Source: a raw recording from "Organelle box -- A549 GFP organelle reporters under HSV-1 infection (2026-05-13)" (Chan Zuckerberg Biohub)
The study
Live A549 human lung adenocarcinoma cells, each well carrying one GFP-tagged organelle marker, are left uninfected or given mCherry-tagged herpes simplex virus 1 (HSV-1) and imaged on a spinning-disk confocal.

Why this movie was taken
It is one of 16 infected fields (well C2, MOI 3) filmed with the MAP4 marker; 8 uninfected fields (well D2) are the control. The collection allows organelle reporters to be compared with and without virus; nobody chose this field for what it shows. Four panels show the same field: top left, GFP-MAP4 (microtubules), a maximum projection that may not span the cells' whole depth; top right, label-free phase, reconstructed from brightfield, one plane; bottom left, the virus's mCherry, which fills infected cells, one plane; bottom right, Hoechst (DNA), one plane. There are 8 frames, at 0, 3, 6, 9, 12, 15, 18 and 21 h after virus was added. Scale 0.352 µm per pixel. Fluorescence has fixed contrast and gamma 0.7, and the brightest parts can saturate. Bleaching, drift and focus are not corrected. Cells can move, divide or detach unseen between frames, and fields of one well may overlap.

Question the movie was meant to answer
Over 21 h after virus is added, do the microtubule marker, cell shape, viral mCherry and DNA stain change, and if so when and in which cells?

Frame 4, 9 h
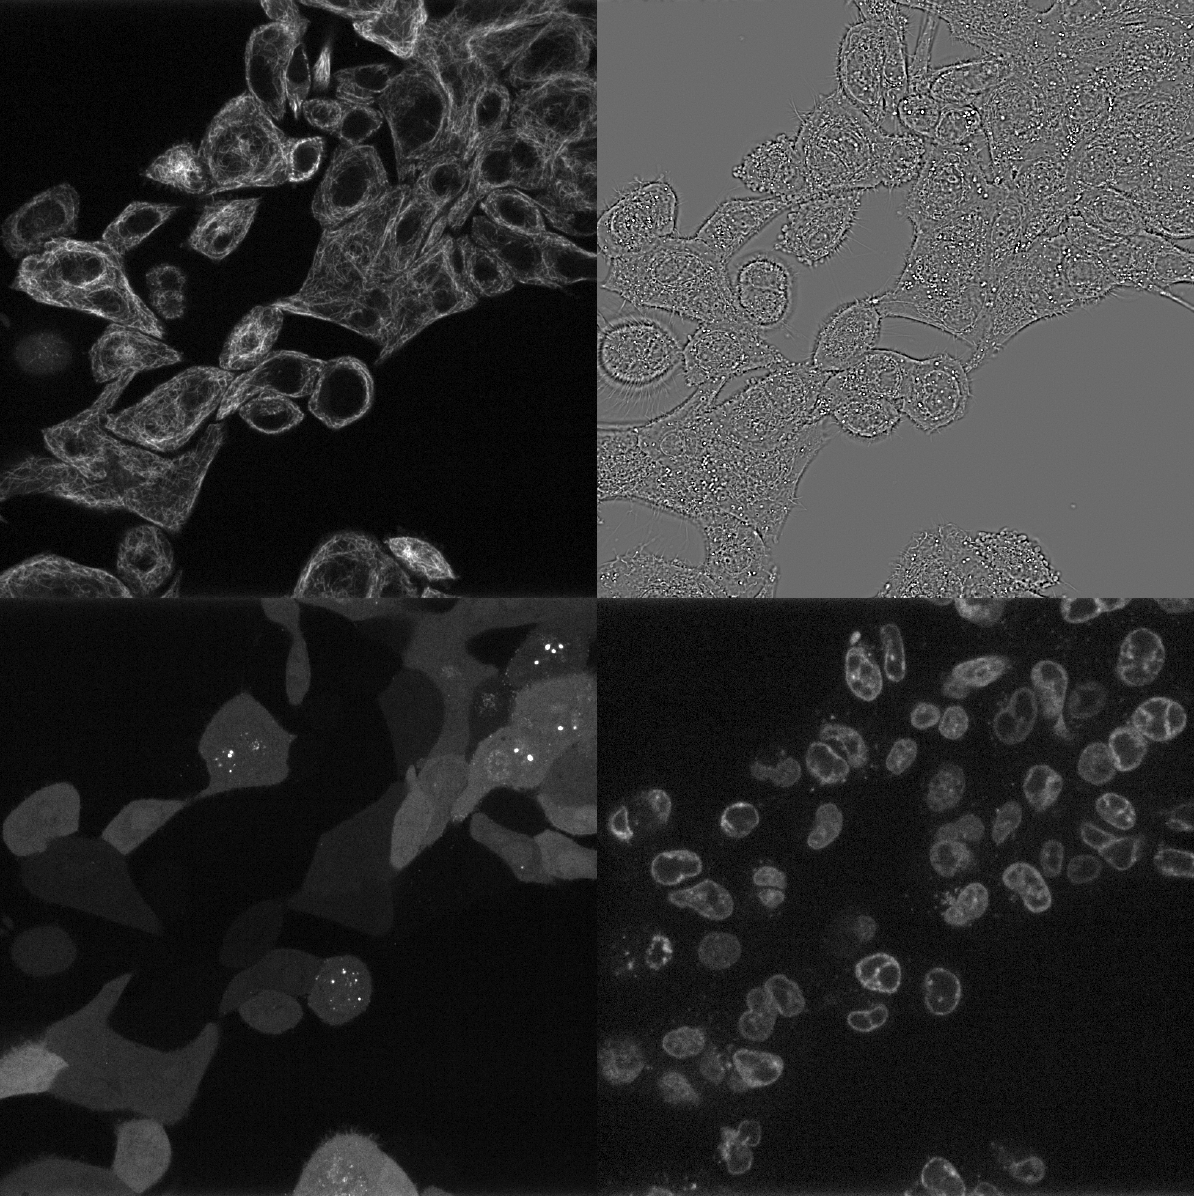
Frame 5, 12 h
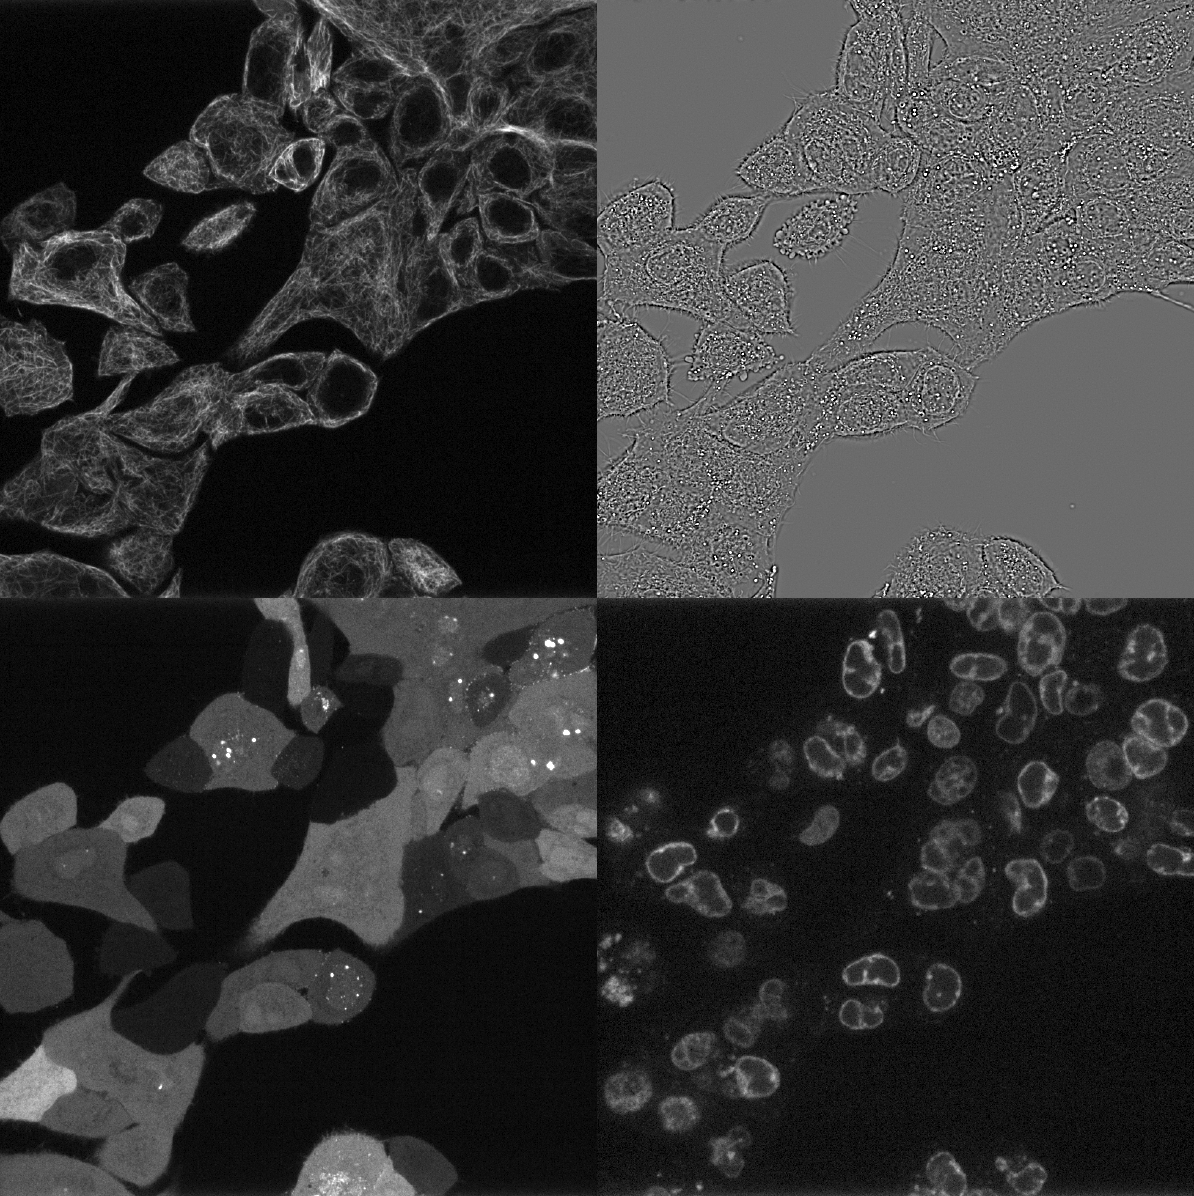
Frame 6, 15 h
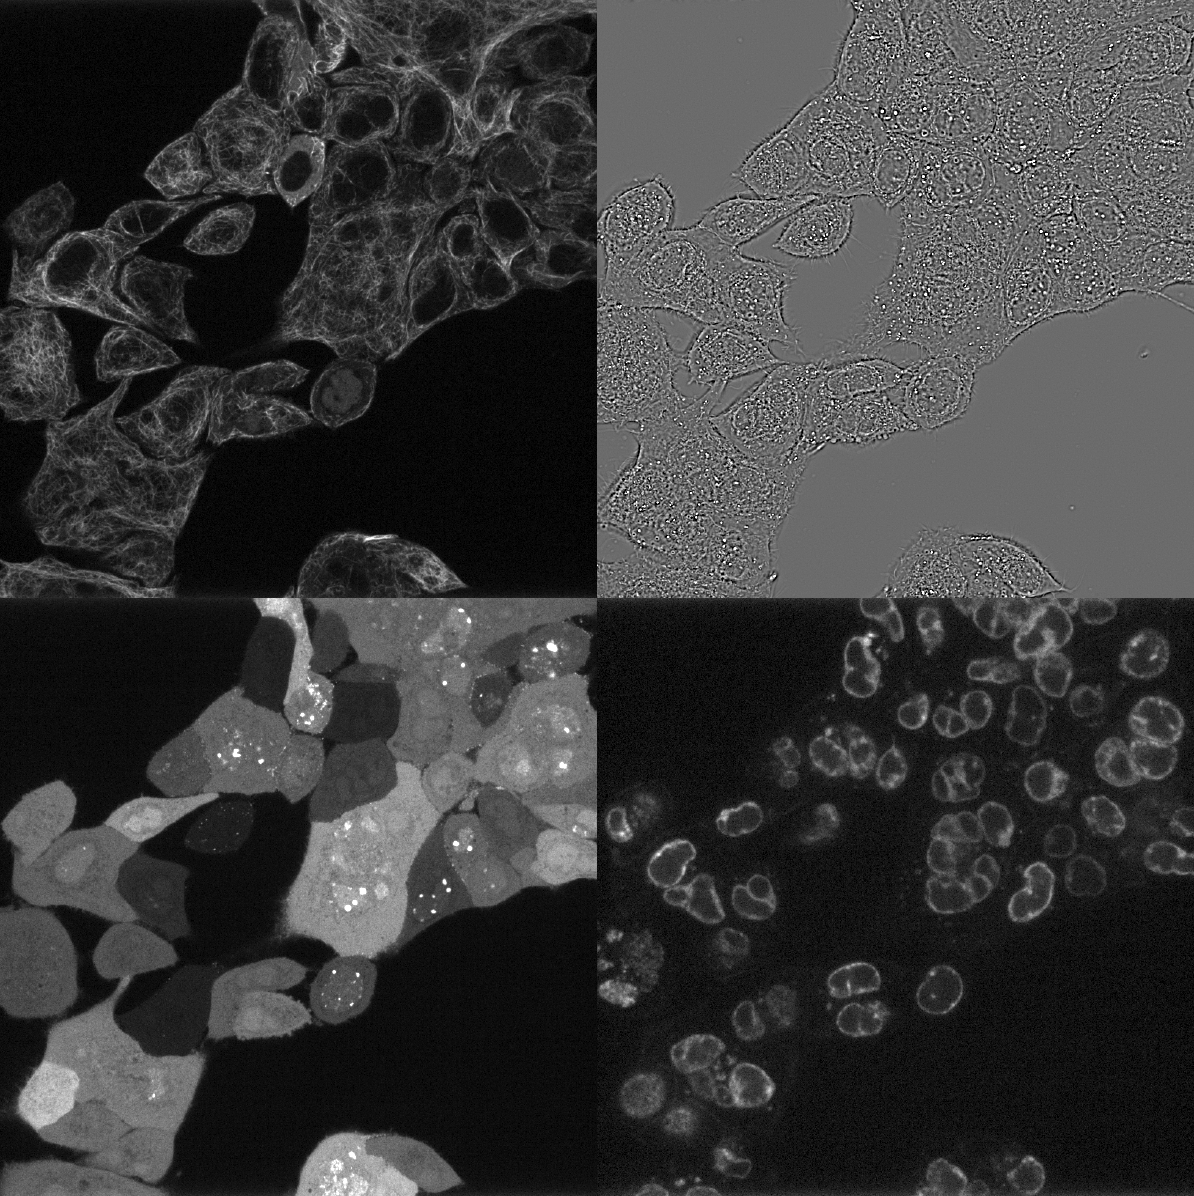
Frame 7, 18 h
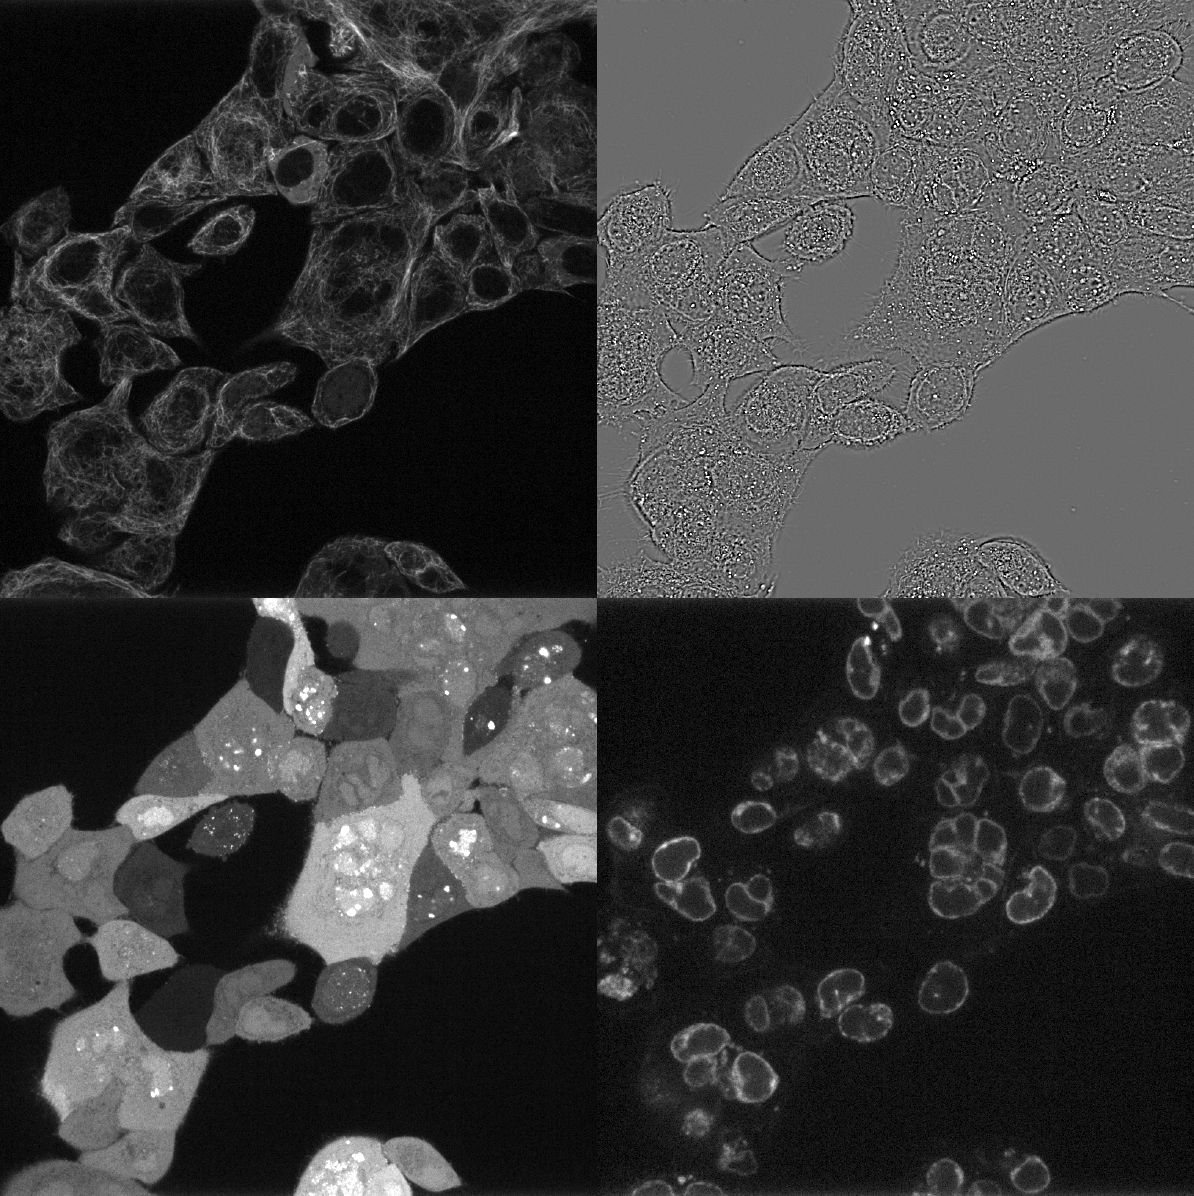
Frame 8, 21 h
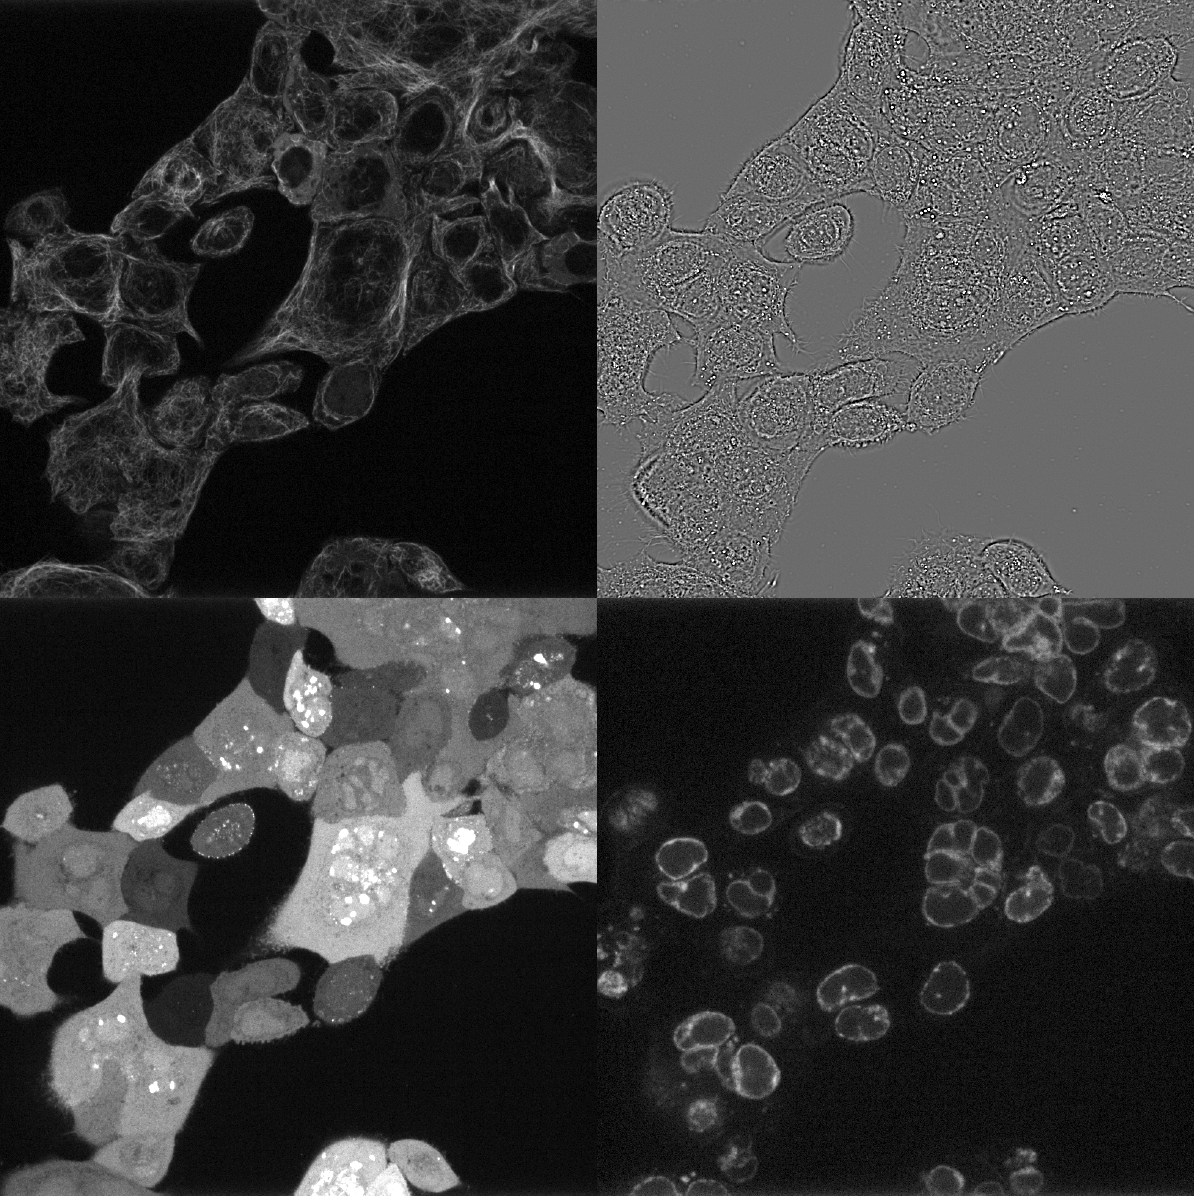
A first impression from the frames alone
A probable syncytium gathers its nuclei into a ring enclosed by microtubules, and the ring widens. Seen: the cell's mCherry rises to match a narrow neighbour and their border partly vanishes by 12 h. About six nuclear profiles are clustered by then, and about seven form a closed rosette by 18 h. The notes give the cluster area growing from about 780 to 1,200 µm². GFP-MAP4 filaments come to curve around it and thin over the nuclei by 21 h. Established: HSV-1 glycoproteins can fuse cells, and dynein gathers nuclei in other syncytia. Inference: nuclei are held in a ring while infected nuclei swell or more join, so microtubules could act as a motor track or simply be pushed aside as a cage. The sequence of clustering first and encirclement later is the informative part.

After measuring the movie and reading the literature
Herpes-fused cell packs nuclei, then microtubules clear
In one herpes-infected lung-cell culture, neighbouring cells appear to fuse and their nuclei become tightly packed, and only after that do microtubules thin out over the nuclei and remain around them; the ring of nuclei does not keep widening, and what packs the nuclei was not tested.

First, the limits. Fusion needs a membrane label, and mechanism needs centrosome labelling and drug tests; none exists here. The shared-centre idea was tested across four cells and mostly failed: a lasting deep GFP focus appears in 1 of 4.

HSV-1 carries a fusion machine, and some strains make giant cells with gathered nuclei (established; PMC10675736). This cell fits. GFP-MAP4 outlines separate cells at 6 h; at 9 h one dim mCherry sheet spans several of their nuclei, with a sharp step to a brighter neighbour. By 12 h the step is gone. Multinucleate cells occur in 4 of 4 infected fields viewed, all from one well, and packed clusters in 0 of 2 uninfected fields by eye. An automatic cluster count did not separate the groups.

The nuclei become packed. Nuclear area over hull rises from 0.73 at 6 h to 0.89 at 12 h and 0.96 at 18 h. Yet the core nuclei's hull barely changes to 12 h (679 to 700 um2) while their area grows from 494 to 623, so swelling may do much of this. One late nucleus, known by its bright Hoechst clump, does move in between 12 and 18 h. Seven profiles are visible, but perhaps four to six nuclei.

The ring does not keep widening: 700, 972, 916, 976 um2 at 12-21 h. The single rise is the late arrival. A mask bridged to a neighbour gives 1155-1257 um2.

The stated order holds in this one cell. GFP over nuclei equals the surround at 12 and 15 h (1.02, 1.07) and falls to 0.66 at 18 and 21 h. Packing came first, so a microtubule cage probably did not do it. The ratio falls in 4 of 4 multinucleate cells, at different times. The final shell resembles that of single nuclei, infected or not (mostly 0.4-0.7), so passive exclusion is the simplest reading.

Could data handling produce it? GFP is a maximum projection that may miss part of the cell, while Hoechst and mCherry are single planes; a focus shift could mimic some clearing or hide nuclei. Field dimming cannot, since the ratio is within frame. Saturation is confined to a small fraction of mCherry pixels (at most 0.8%). Three-hour gaps hide the fusion itself.

What remains new is small: a live HSV-1 example timing packing before clearing, n of 1. The nearest precedent on microtubules in viral syncytia is recalled, not read. Membrane and pericentrin labels, z-stacks every 5-10 min, and nocodazole after fusion would decide between pulling and swelling.

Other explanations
Some of these can be true together, so the figures do not sum to 100.
1. Separate overlapping cells (about 5%). For: one plane, no membrane dye. Against: uniform mCherry over all nuclei, sharp steps to true neighbours, loss of the earlier step.
2. Pre-existing multinucleate cell (about 3% here, higher elsewhere: C_2_5 has a three-nucleus mass at 0 h that may be one cell). Against here: separate GFP outlines at 6 h.
3. Packing by nuclear swelling and crowding, no motor (about 50%). For: core hull 679 to 700 um2 while nuclear area rises 494 to 623. Against: the late nucleus moves in, and much free cytoplasm remains.
4. Active microtubule cage that gathers nuclei (about 8%). For: curved bundles at 18-21 h. Against: packing is 0.89 at 12 h while GFP ratio is still 1.02; single nuclei show a shell.
5. Focus or projection change (about 15%). For: the GFP projection may not span the cell. Against: the fall comes at different times in different cells.
6. Viral microtubule dismantling as sole cause (about 10%). For: PMC2882321. Against: surrounding band stable at 98-100 from 15 to 21 h.

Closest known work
Nearest opened: PMC10675736 (matching passages): an HSV-1 strain fuses Vero cells and 'the nuclei closely gathered on the same plane'. Same: HSV-1 syncytia with gathered nuclei. Differs: fixed cells, no microtubules, no timing. Left as new: the live order of packing before microtubule clearing, in one cell.
PMC13556964 (matching passages): review of syncytium-forming HSV-1. Same: fusion. Differs: no nuclear arrangement or microtubule role in passages read.
PMC2882321 (matching passages): ICP0 disrupts microtubules in HSV-1-infected cells. Same: microtubule change. Differs: not syncytia; networks here persist to 21 h.
PMC8699624 (matching passages): Zika viroplasm with microtubule cage and core. Same: geometry. Differs: another virus, and it surrounds viroplasm, not nuclei.
PMC2788420 (matching passages): centrosome proteins on nuclei in fused muscle heterokaryons. Same: microtubule organisers in fused cells. Differs: no virus.
PMC8104966 (opened, no match): SARS-CoV-2 syncytia.
Memory only: Holmes and Choppin 1968, microtubules in movement and alignment of nuclei in virus-induced syncytia; two guessed ids were not in the open collection. Probably the nearest precedent, unchecked.

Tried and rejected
Ring widening: a nucleus joining plus a bridged mask. Seven nuclei as a firm count: walls inside one nucleus mimic several. Shared central microtubule organiser as a general feature: 1 of 4 cells. mCherry puncta at the core as a general feature: mask cannot exclude nuclei. Automatic touching-nuclei count as control test: uninformative in crowded fields. Single-nucleus areas and GFP ratios over time: noisy, 0 h differs. mCherry equalisation alone as proof of fusion: neighbours also brighten, so loss of the border step was used.

